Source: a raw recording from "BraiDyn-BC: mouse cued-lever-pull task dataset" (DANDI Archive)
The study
25 water-restricted, head-fixed mice learned over 15 sessions to pull a lever with the right forelimb within 1 s of a tone and hold it for water. The collection relates cortex-wide activity to movement and learning, with rest and sensory-stimulation recordings too.

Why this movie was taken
One of many routine recordings, not chosen for its content and possibly uneventful. Awake female VG1-GC#109 (VGluT1-Cre::Ai162, 123 days), training day 5. GCaMP6s in excitatory neurons reports population calcium, not single cells, through intact skull. Olfactory bulbs top, visual cortex bottom, left hemisphere left. Left panel: blue-excited fluorescence, fixed contrast. Right panel: blue minus violet dF/F (blood-flow signals reduced, some remain on vessels), against each pixel's 25th percentile, -8.3% black to +30.7% white. Each frame averages 9 raw frames, about 0.3 s; 0 to 59.4 s, excerpt of a longer session. Motion-corrected; no bleaching correction stated. No spatial scale. Tones with successful pulls: 3.9, 15.5 s; water: 4.1, 15.7 s. Pulling bouts: 0.1, 4.1-8.6, 10.6-11.8, 15.6-19.0, 22.3-23.2, 24.9-34.3, 38.0-40.2, 41.9-42.9, 45.8-48.0, 50.2-51.2, 54.8-55.3, 57.9-58.5 s; licking mostly overlaps these.

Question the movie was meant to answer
Does activity across dorsal cortex change around tones, pulls, licks and water, and if so where and when?

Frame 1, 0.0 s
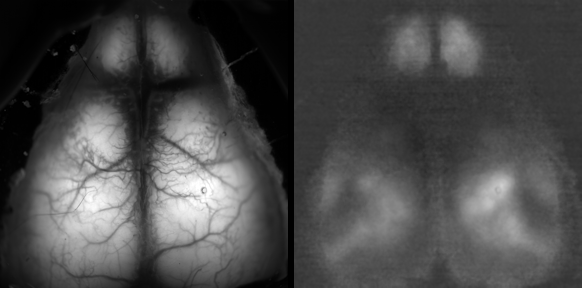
The dorsal cortex and olfactory bulbs of this mouse carry GCaMP6s in VGluT1-expressing excitatory neurons, so each pixel pools calcium from many cell bodies, dendrites and axons. Spiking and synaptic input open calcium channels, and the slow GCaMP6s decay stretches brief bursts by several tenths of a second or more. In other mouse work, the auditory cortex receives the tone, frontal motor areas help launch and hold a forelimb pull, and somatosensory areas receive touch and limb feedback, while arousal and movement raise activity across much of the cortex. The right forelimb is controlled mainly by the left hemisphere. The session asks how these areas respond around tones, pulls, licks and water on day 5 of learning.

The cortex is already unevenly active around a brief pull and lick contact logged at 0.1 s. Both olfactory bulbs are well above their own baselines, perhaps from sniffing. Paired central-posterior territories, probably limb somatosensory and adjoining parietal cortex, are also raised, with bands running posterolaterally around a quieter pocket that may be barrel cortex. Frontal and midline cortex stays low. The strongest patch lies in the right hemisphere, toward the anterolateral end of this territory, where forelimb cortex is expected, so a right-forelimb command alone does not explain it; posture, left-limb movement or spontaneous activity could contribute.

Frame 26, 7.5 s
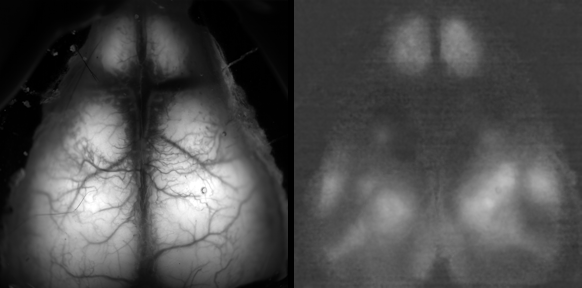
The cortex passes through three patterns around the rewarded pull: frontal activity before it, a brief broad rise at its onset, then sustained limb somatosensory–parietal activity. First, by 1.2 s, after the brief early pull, excitatory activity has dropped below baseline across most of the cortex while the bulbs stay high; the bulbs are low by 2.4 s.

At 3.6 s, just before the 3.9 s tone, broad paired frontal motor territories and lateral patches, perhaps whisker or face somatosensory cortex, are active, while central-posterior cortex is low. The tone cannot have triggered this; it could be spontaneous quiet-state activity or preparation, and it is already weakening at 3.9 s.

By 4.2 s, as pulling and licking begin, nearly all dorsal cortex rises together. By 5.1 s frontal cortex has quieted and the bulbs and limb somatosensory–parietal territories are high, persisting to 7.5 s. Sustained movement, limb feedback and sniffing probably maintain this. The right-hemisphere excess now sits mainly at the anterolateral end, where forelimb somatosensory cortex is expected relative to hindlimb cortex [PMC10097678], while the central patches are nearly equal. That points to left-forepaw or postural input beside the right-forelimb pull.

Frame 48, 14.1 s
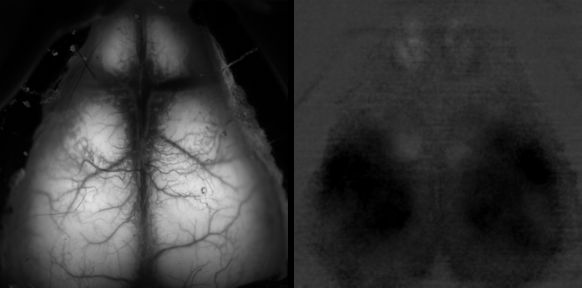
The cortex goes through a full on-off cycle with no tone or water at the pull, so neither is needed for the central-posterior pattern. Limb somatosensory–parietal territories stay high and nearly symmetrical at 8.7 s, as the pull ends, then collapse by 9.6 s, and by 10.2 s most of the cortex is below baseline, deepest anterolaterally. That speed suggests many excitatory neurons cut their firing together and left GCaMP6s to decay.

At 10.5–10.8 s, around the onset of an unrewarded pull with licking, activity rises in frontal cortex and then across frontal and posterior cortex together, probably arousal plus motor drive. By 11.4 s limb–parietal cortex is strongest, clearly more on the right, which right-forelimb feedback alone would not produce; left-limb or postural movement may add to it. At 12.0 s, just after release, the limb pattern still dominates.

After this pull too, the cortex falls below baseline, first deepest anterolaterally at 12.9 s, then across lateral and central-posterior cortex by 14.1 s, sparing small paired medial, probably motor, patches. Reduced excitation is likely, though residual blood-volume signal could deepen the trough. The bulbs outlast both cortical drops, then fade, suggesting separate, perhaps sniff-related, drive.

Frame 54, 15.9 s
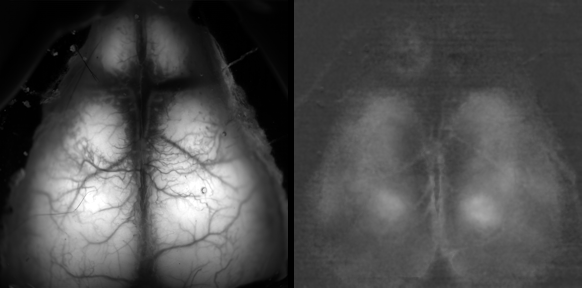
The cortex passes through the same sequence as in the first rewarded trial: a frontal–lateral pattern before the tone, then a limb–parietal one with the pull. From 14.4 s, excitatory activity grows out of the small spared medial patches into broad paired frontal motor territories. Paired posterolateral patches, probably whisker somatosensory cortex, join and peak with them at 15.0 s while central-posterior cortex stays low. Both are fading by 15.3 s, before the 15.5 s tone, so this looks more like a spontaneous quiet-state burst than steadily building preparation, though anticipation remains possible.

Around the tone and pull onset, posterior, probably visual, cortex rises bilaterally at 15.6 s. By 15.9 s most of the dorsal cortex is raised, including the anterolateral trough, with the strongest patches in limb–parietal cortex, again stronger on the right. Arousal, movement and limb feedback probably combine here. Tone, pull and water fall too close together to separate, and bright midline vessels indicate some residual blood-flow or motion signal.

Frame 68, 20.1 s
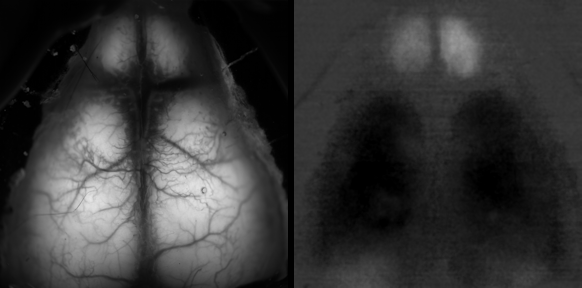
The cortex narrows from widespread activation to sensory territories during the rewarded pull, then shuts down after it. Limb somatosensory–parietal cortex is strong at 16.5 s as frontal activity fades. By 17.4–18.0 s the excitatory signal is confined to compact patches, posterolateral bands and separate lateral patches, perhaps face or mouth cortex. Limb feedback and licking or whisking could sustain this pattern. The left limb patch matches or exceeds the right at 18.0 s, so the rightward bias is not fixed.

After the pull ends at 19.0 s, limb–parietal activity has largely collapsed by 19.5 s while the lateral patches persist, suggesting separate, possibly orofacial, drive. By 20.1 s frontal through central-posterior cortex is far below baseline, while far posterior, probably visual, cortex is spared. Midline vessel signal fades too, so blood flow or motion may contribute.

The bulbs, weak during this pull, rise as cortex falls, right first. My idea that they merely outlast cortical activity was therefore too narrow; post-movement sniffing is possible.

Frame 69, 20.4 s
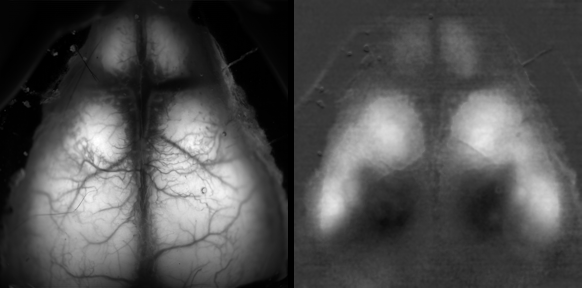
The frontal motor and lateral cortex rebound together from deep suppression, 1.4 s after the pull ended and with no tone, water or new pull logged. Within about 0.3 s, excitatory activity fills both frontal territories and runs along lateral strips to strong posterolateral patches, probably whisker somatosensory cortex, while central-posterior cortex stays low. Frontal fluorescence brightens by a similar amount in the blue-excited view too, so the correction alone did not create this. Sharp vessel and skull edges suggest slight movement, but not a signal this broad and regional.

This pattern resembles those before both tones, so its appearance here weakens anticipation as a necessary cause. The load sensor registers almost no body movement from 20 to 22 s, about a tenth of the session average, which favours a recurring quiet-state burst over gross movement. Reciprocal motor–whisker connections, known from other work, could recruit these areas together, with callosal or shared thalamic input aligning the hemispheres; unlogged whisking or orofacial movement remains possible. Unlike at 14.4 s, the burst does not visibly start from spared medial patches. The bulbs fade as it rises, again suggesting separate drive.

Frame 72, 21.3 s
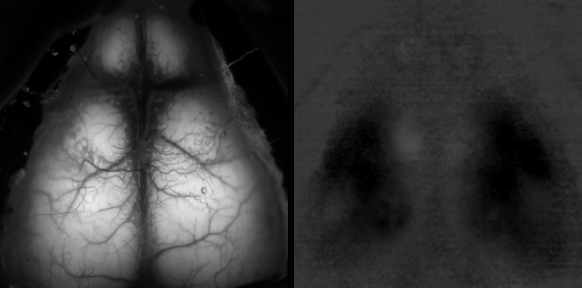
The frontal–whisker burst ends almost as abruptly as it began, and suppression spreads into the territory it occupied. Excitatory signal in both hemispheres drops sharply by 20.7 s and is nearly gone by 21.0 s, leaving faint whisker-cortex and medial frontal patches. Such a fall suggests that most neurons had stopped their synchronous firing by about 20.4 s and that much of what followed was GCaMP6s clearing its calcium.

Central-posterior cortex, already low, deepens through 21.0 s. By 21.3 s the trough extends anterolaterally over the former lateral strip, while a small medial, probably motor, patch persists, clearest on the left. Recurrent inhibition or withdrawal of thalamocortical drive could produce this silence, though delayed blood-volume signal might deepen it.

No pull has just ended, so stopping a pull is not required for a deep trough. The spared medial cortex recalls 14.1 s, which preceded a burst. The bulbs also return to about baseline.

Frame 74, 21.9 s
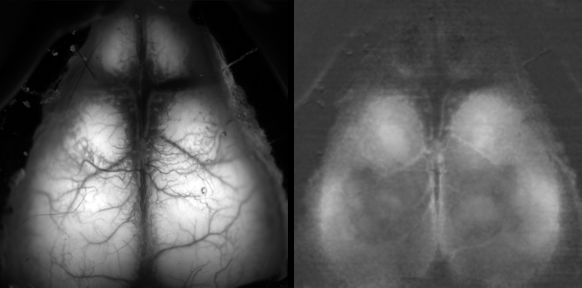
The frontal motor and whisker cortex burst again, about 1.2 s after the burst at 20.4 s, and this time recruitment spreads to most of the dorsal cortex as licking begins and shortly before the pull logged at 22.3 s. By 21.6 s excitatory activity fills paired frontal territories and separate lateral patches, while central-posterior cortex between them is still suppressed. The left frontal focus covers the medial patch spared at 21.3 s, strengthening the idea, from 14.1 s, that this motor cortex helps seed a burst.

By 21.9 s the lateral cortex is stronger and joined to the frontal areas, and central-posterior cortex has risen above baseline, with small paired islands in probable limb–parietal cortex. Lick-sensor contacts start at 22.0 s, within this interval, so the broad phase probably belongs to movement that begins before the lever moves, with arousal widening it. The earlier frontal burst, like the one at 20.4 s that led to no pull within a second, may need no movement at all; rebound from inhibition could restart it. Bright vessels suggest residual blood flow adds to the diffuse rise. The bulbs stay low, so they do not share this drive.

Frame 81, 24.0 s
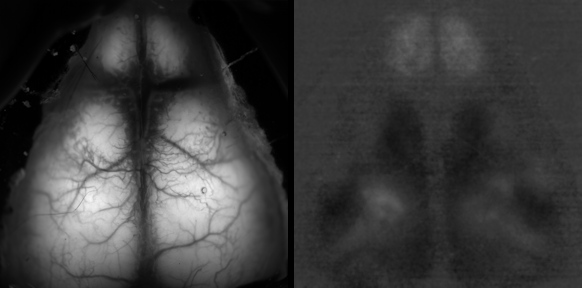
The cortex hands activity from frontal and whisker territories to limb somatosensory–parietal cortex around an unrewarded pull, then shuts down in stages. The paired islands seen at 21.9 s grow into compact patches by 22.2 s as the frontal burst fades. They started before the logged 22.3 s pull but with the onset of licking, so body movement or central drive probably contributes alongside feedback from the pull. By 22.5–22.8 s, posterolateral bands and posterior, probably visual, cortex join, while the lateral pocket of probable barrel cortex falls quiet. This repeats the rewarded sequence without tone or water.

After the pull ends at 23.2 s, the limb patches outlast the other cortex, fading by 24.0 s with the left stronger. Feedback from right limbs plus slow GCaMP6s decay could produce that. Medial frontal cortex now forms the deepest trough together with the barrel pockets, so its sparing at 14.1 and 21.3 s is not a rule. Midline vessel signal also fades, so blood flow or motion may contribute. The bulbs dip during the pull and rise after it, as at 20.1 s, perhaps with renewed sniffing.

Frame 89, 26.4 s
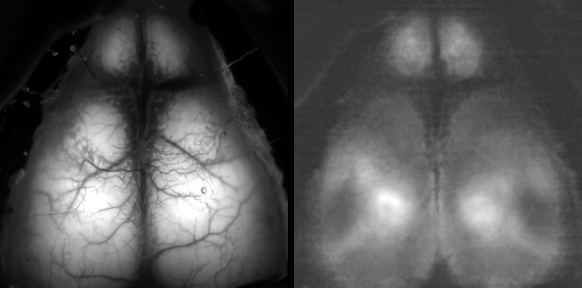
The cortex goes from near-global suppression into the limb somatosensory–parietal pattern, but slowly: it becomes strong more than a second into an unrewarded pull starting at 24.9 s, with licking from 24.7 s. At 24.3 s the trough covers almost all dorsal cortex and the left limb patch has nearly faded. By 24.9 s activity has returned weakly and diffusely, with lateral patches, perhaps face or whisker cortex, standing out at 25.5 s. Body movement is only about half the session average from 24 to 26 s, which may explain the weak start.

The left limb patch then grows, and by 26.4 s both sides are intense, joined by posterolateral bands around quiet probable barrel pockets. Left-first growth fits feedback from right limbs; the right side's catch-up suggests bilateral or postural movement, or rising arousal. No frontal–whisker burst is visible from 24.3 to 24.9 s, so a burst probably need not precede a pull.

Midline vessel signal is strong from 24.9 to 26.1 s, then collapses as limb cortex peaks, so the same blood-flow or motion signal is unlikely to explain those patches. The bulbs dip, then rise with limb cortex, perhaps through sniffing, so they do not simply oppose cortical activity.

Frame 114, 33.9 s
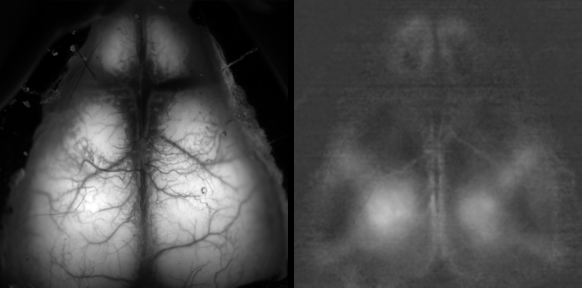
The limb somatosensory–parietal cortex reaches the strongest activity yet, then stays active for more than seven seconds within one long unrewarded pulling bout, far longer than a single burst plus GCaMP6s decay would last, so its excitatory neurons must be driven repeatedly. Both patches exceed the display limit of about 31% at 26.7–27.3 s, are still near 27% at 27.6 s, weaken to about 15% by 31.2 s, then recover at 32.7 s, the left more. That recovery argues against simple bleaching; sensory adaptation and changing movement or force are likelier. Body movement stays well above average through the bout, consistent with continuing limb and postural input.

Frontal and medial frontal cortex stays near baseline, falling only slightly below it at 33.6 s, so continued pulling probably needs no strong bulk activation there, though sparse firing could be hidden. The probable barrel pockets also sit at baseline at 28.8 s beside strongly active neighbours, perhaps through inhibition or residual blood volume.

By 33.9 s, before the logged end at 34.3 s, the posterolateral bands fade and compact limb patches remain, the left stronger, as right-limb feedback would give. The bulbs, high through 32.7 s, fall to near baseline over about a second while limb cortex persists, further supporting separate, perhaps sniff-related, drive.

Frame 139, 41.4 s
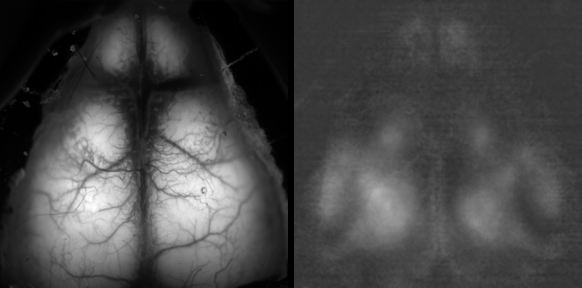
The cortex repeats the full sequence around an unrewarded pull: suppression, a frontal–whisker burst, broad activation, then the limb–parietal pattern. Around the end of the long bout, with brief licking at 34.0–34.4 s, activity widens at 34.5 s; then it collapses, deepest anterolaterally at 35.4–36.0 s. By 36.3 s weak excitation has returned in both frontal motor territories while posterior and lateral cortex is still below baseline.

This burst builds in steps for almost two seconds: it is strong by 36.9 s, intense with the lateral strips by 37.8 s, and peaks as the pull logged at 38.0 s begins. Body movement is only about a fifth of the session average from 36 to 38 s, so gross early movement is an unlikely cause; preparation, or a quiet-state burst that ends in movement, remains possible. The bulbs are deeply low then and high by 40.2 s, though blood-volume signal may exaggerate the dip.

By 39.0 s activity covers most of the cortex, and by 40.2 s it has narrowed to limb–parietal cortex as frontal activity subsides. At 41.4 s, 1.2 s after the pull ended, these patches persist with small paired frontal islands and lateral crescents, perhaps whisker or face cortex. Body movement from 40 to 42 s is the highest in the recording, so movement off the lever probably sustains limb cortex; shutdown follows stillness more than release.

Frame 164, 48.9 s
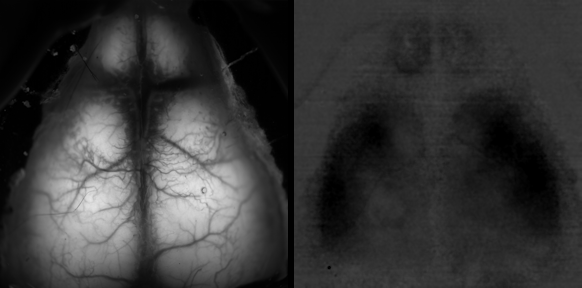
The cortex runs two more unrewarded pull cycles, but between them a frontal burst arises and dies before the next pull. During the 41.9–42.9 s pull, limb–parietal cortex stays active, with posterolateral bands and high bulbs, while the small frontal islands fade rather than visibly growing into a burst. By 43.8 s, 0.9 s after release, excitation has collapsed, reaching its floor anterolaterally and laterally at 44.4 s.

Within 0.3 s, at 44.7 s, frontal motor and lateral cortex burst out of this trough, stronger on the left, while limb–parietal cortex stays low. By 45.3–45.6 s the burst is gone and central and lateral cortex is below baseline again, before the pull logged at 45.8 s. As at 20.4 s, a burst can therefore end without passing directly into movement, and body movement is again about a fifth of average. Many bursts do come within about a second of a pull, so preparation or a shared arousal trigger remains possible.

Activity is broad at 46.5 s and limb–parietal by 47.7 s, fitting limb feedback. At 48.9 s, 0.9 s after release, the lateral trough returns, with medial frontal cortex and a faint left limb patch less suppressed. The bulbs outlast the first shutdown but not the second, so their drive is not locked to release.

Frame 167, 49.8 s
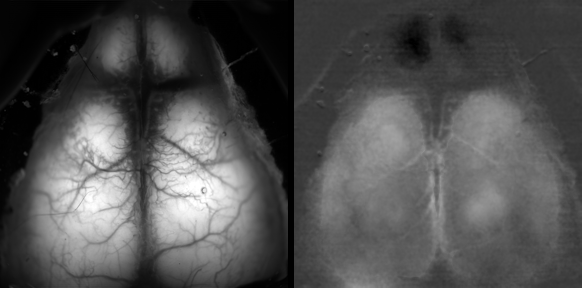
The cortex swings from suppression to broad excitation within about 0.6 s, starting in frontal motor territory and becoming widespread before the pull logged at 50.2 s. The trough first moves posteriorly: by 49.2 s it covers both limb–parietal territories, nearly erasing the faint left limb patch, while anterior frontal cortex starts to recover, right first. By 49.5 s both frontal territories are active and posterior, probably visual, cortex is rising on the left, yet the lateral pockets of probable whisker cortex remain suppressed. Frontal bursts therefore do not always recruit whisker cortex together, as I suggested at 20.4 s.

By 49.8 s activity is nearly cortex-wide, with a compact right limb patch. Feedback from the logged pull cannot explain it, but licking begins at 49.9 s, within this interval, so the broad phase probably accompanies tongue, jaw and postural movement, with arousal. The frontal lead, which precedes licking, is compatible with preparation or a shared arousal trigger. Bright vessels suggest that blood flow inflates the diffuse rise. The bulbs fall well below baseline as the cortex rises, deeper on the left, so their drive again differs.

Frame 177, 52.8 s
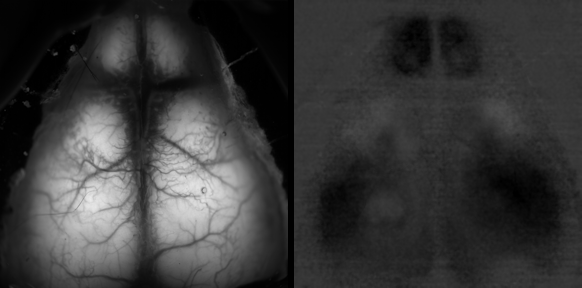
The cortex completes another unrewarded pull cycle, and its limb drive shifts from right to left. At 50.4–50.7 s, just into the pull, the right limb–parietal patch leads, elongated anterolaterally, while medial frontal activity fades and the probable barrel pockets quiet. By 51.0 s, still within the pull, the left patch is stronger, and at 51.3 s lateral, perhaps face or mouth, cortex is bright. Early postural or left-limb movement followed by right-limb feedback would explain this order. Midline vessel signal is nearly gone by 50.7 s while the limb patches strengthen, so it cannot account for them.

Excitation then collapses within about a second. The left limb patch outlasts the right, as after several earlier pulls, and remains as a faint island at 52.8 s, when troughs fill the lateral pockets and the right one spreads anteromedially. Frontal cortex fades only to about baseline this time: paired anterolateral patches left from the pull dwindle through 52.8 s without a frontal trough. The bulbs rise from suppressed to moderately active between 50.7 and 51.3 s, then drop below baseline by 52.2 s, consistent with a brief sniffing bout.

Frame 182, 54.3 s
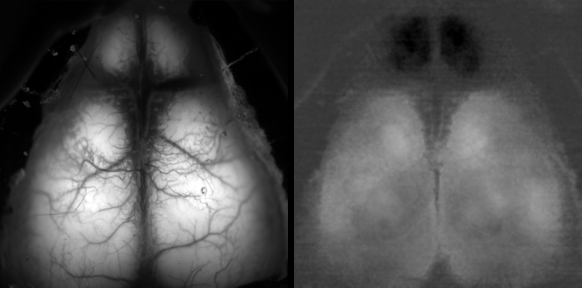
The frontal motor cortex recruits the rest of the dorsal cortex in steps, then broad excitation follows about 0.5 s before the pull logged at 54.8 s. The anterolateral remnants had faded almost to baseline at 52.8 s; medial frontal patches appear beside them by 53.1 s, and both frontal territories are active by 53.4 s. Probable whisker cortex first climbs out of its trough, then becomes strongly active at 54.0 s, while limb–parietal cortex stays suppressed. A frontal lead of several tenths of a second would fit motor-to-whisker drive, though shared thalamic input or unlogged whisking could produce the same order.

Recruitment then accelerates. Within 0.3 s, by 54.3 s, limb–parietal and posterior cortex rise too, just as lick contacts begin, so this broad step probably reflects oral and postural movement with arousal rather than the lever pull itself; a little residual blood flow may inflate it. The gradual frontal build-up starts about a second before licking and is compatible with preparing an uncued action, but cannot prove it. The bulbs stay deeply low throughout, easing only slightly at 54.3 s.

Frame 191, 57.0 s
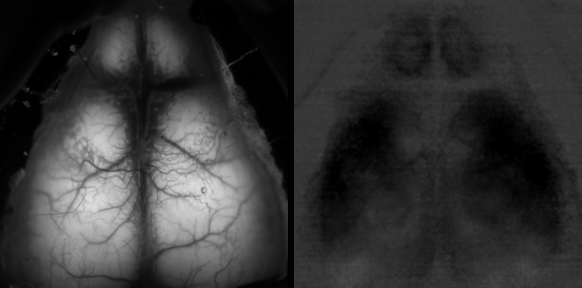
The cortex hands excitation from frontal motor to limb somatosensory–parietal territories around another unrewarded pull, then falls silent from front to back. By 54.6 s, with licking under way, limb–parietal cortex is rising, left more strongly at its anterolateral end, just before the logged 54.8 s pull, so early movement or central drive probably adds to limb feedback. By 55.2 s frontal activity is fading and the probable barrel pockets are quieting. Limb patches and posterolateral bands stay intense at 55.8 s, half a second after release; paw return and slow GCaMP6s kinetics could both contribute.

Frontal cortex dips below baseline by 56.4 s while limb patches are still decaying. By 57.0 s the deepest trough, at least 8% below baseline, is anterolateral and lateral, whereas small medial frontal islands have dropped only about 2%. They look weakly suppressed rather than recovered, so inhibition or loss of drive is probably less complete there. The bulbs swing from low to high by 55.8 s, outlast the limb peak, then drop below baseline by 57.0 s, consistent with another brief sniffing bout.

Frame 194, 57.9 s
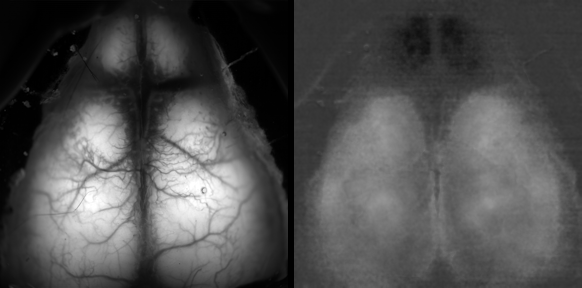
The cortex flips from near-global suppression to another frontal–whisker burst, then to broad excitation as licking (57.8 s) and the pull logged at 57.9 s begin. By 57.3 s the trough has spread back over limb–parietal and posterior cortex, leaving small medial frontal islands less suppressed. Within 0.3 s both frontal motor territories are strongly active, with lateral strips reaching probable whisker cortex, more clearly on the left, while central-posterior cortex is only near baseline. Such an abrupt rise implies synchronous firing across many excitatory neurons, perhaps on release from inhibition or with a thalamic volley; preparation or a shared arousal trigger remains possible.

The burst is strongest just lateral to the medial islands, in cortex deeply suppressed moments before, which weakens my suggestion at 21.9 s that the islands seed it. The stepwise recruitment at 54.3 s is also not obligatory.

By 57.9 s frontal activity is easing and paired limb–parietal islands emerge. Averaging over about 0.3 s cannot tell whether they follow paw feedback, licking or central drive. Vessel edges suggest some motion or blood-flow signal. The bulbs deepen as the burst starts, then ease slightly.

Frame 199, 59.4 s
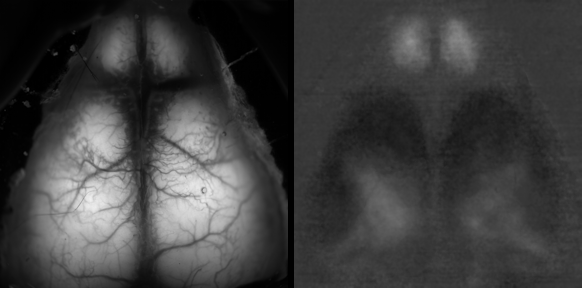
The cortex completes one more unrewarded pull cycle, shifting excitation from frontal motor to limb somatosensory–parietal territories and then shutting down from front to back. During the 57.9–58.5 s pull, the limb islands grow into intense paired patches, with a small right focus at 58.2 s, while frontal activity fades and the probable barrel pockets quiet. Midline vessel signal is nearly gone by 58.5 s as the patches strengthen, so limb feedback explains them better than blood flow or motion.

The limb patches stay strong at 58.8 s, after release, as frontal cortex returns to baseline. Frontal cortex then drops below it, left first, and by 59.4 s is in a moderate bilateral trough, about half as deep as those at 44.4 and 57.3 s. The limb signal fades together over about 0.6 s, leaving the left stronger, as GCaMP6s clears calcium after firing falls. The bulbs reverse from suppressed to high by 58.8 s and outlast the cortex, perhaps through sniffing.

Across this excerpt, the sequence follows pulling with or without reward, and its broad phase starts close to licking. It cannot isolate tone or water effects.

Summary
Excitatory neurons across this mouse's dorsal cortex fire in large, mostly bilateral assemblies, and GCaMP6s pools and slows their activity. The cortex repeatedly cycled through frontal motor and lateral, probably whisker, bursts (3.6, 15.0, 20.4, 21.6, 37.8, 44.7, 54.0, 57.6 s), brief broad excitation (4.2, 15.9, 21.9, 49.8, 54.3 s), limb somatosensory–parietal activity during pulling (5.1, 16.5, 26.4, 47.7, 58.5 s), then suppression (10.2, 20.1, 24.3, 35.4, 44.4, 57.0 s). The phases relate differently to movement: across 2 s intervals limb–parietal activity closely followed the body-movement sensor (correlation 0.86), whereas frontal activity did not (about 0). Limb and postural feedback or movement-linked arousal could explain the first; frontal bursts mostly arose during near-stillness. Limb–parietal cortex peaked above about 31% at 26.7–27.3 s and stayed active for over seven seconds in the 24.9–34.3 s bout, requiring repeated drive. Inhibition or reduced thalamic input may produce the troughs, though blood volume could deepen them. Steps varied: the 20.4 and 44.7 s bursts collapsed without leading straight into a pull, no burst preceded the 24.9 s pull, and at 41.4 s vigorous movement after release kept limb cortex active. The olfactory bulbs tended to rise about half a second after limb–parietal cortex and to be low during frontal bursts.

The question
Partly. Cortical activity clearly changes around pulls: frontal, often with lateral, cortex rises within about a second before many of them (37.8, 49.5, 54.0, 57.6 s), more than randomly placed times would give in this short excerpt; limb–parietal cortex dominates during them (26.4, 47.7, 58.5 s); and at least partial suppression usually follows within about two seconds of release (20.1, 44.4, 48.9, 57.0 s). Licking marks a third step: broad excitation begins close to lick onset, and at 21.9, 49.8 and 54.3 s it comes 0.3–0.5 s before the logged pull, so the pull itself is not its trigger. Unrewarded pulls show the same sequence, so tone and water are not required. With only two tones, each followed within 0.2 s by a pull and water, their effects cannot be separated. In another session of this mouse, limb–parietal cortex also rose strongly after some missed tones with licking but before any pull, so that pattern is not specific to the lever. Pulls fill nearly half the excerpt, and residual vessel signal limits certainty.

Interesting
1. Frontal–lateral bursts arise within about 0.3 s from suppression (20.4, 44.7, 57.6 s) while central-posterior cortex stays near or below baseline and the body is nearly still. Another session of this mouse shows an equally strong frontal burst about four seconds before any pull, favouring quiet-state synchrony over obligatory preparation; unlogged whisking remains possible. In other work, epileptiform events in some GCaMP6 mice are large, bilaterally symmetric and strongest in anterolateral cortex, but were not seen in VGluT1(Slc17a7)-Cre;Ai95 mice [PMC5604087]; that remains a low-confidence possibility here. I am sure of the pattern, not its cause. Test with unaveraged frames, face video, electrical recordings and virally labelled mice.

2. The olfactory bulbs are deeply low as frontal cortex bursts (37.8, 54.0 s) and high as cortex shuts down (20.1, 59.4 s), but they are not independent: they follow limb–parietal cortex by about 0.6 s, here and in another session. Sniffing with or after movement could produce this. The lag is fairly certain; sniffing is a guess, and blood flow may contribute. Test with nasal airflow recording and naris blockage.

3. Left and right limb cortex do not keep one ranking. The right leads early in the excerpt, mainly at the anterolateral end where forelimb cortex is expected (5.1, 11.4 s), although the right forelimb pulls; the left patch often outlasts the right late in or after pulls (24.0, 33.9, 52.8, 59.4 s). The strongest central patches probably include hindlimb and trunk cortex, so posture and the other paws may matter as much as the pulling limb. Moderate confidence. Test by tracking all paws, mapping each limb by touch, averaging many pulls and training left-limb pulls.

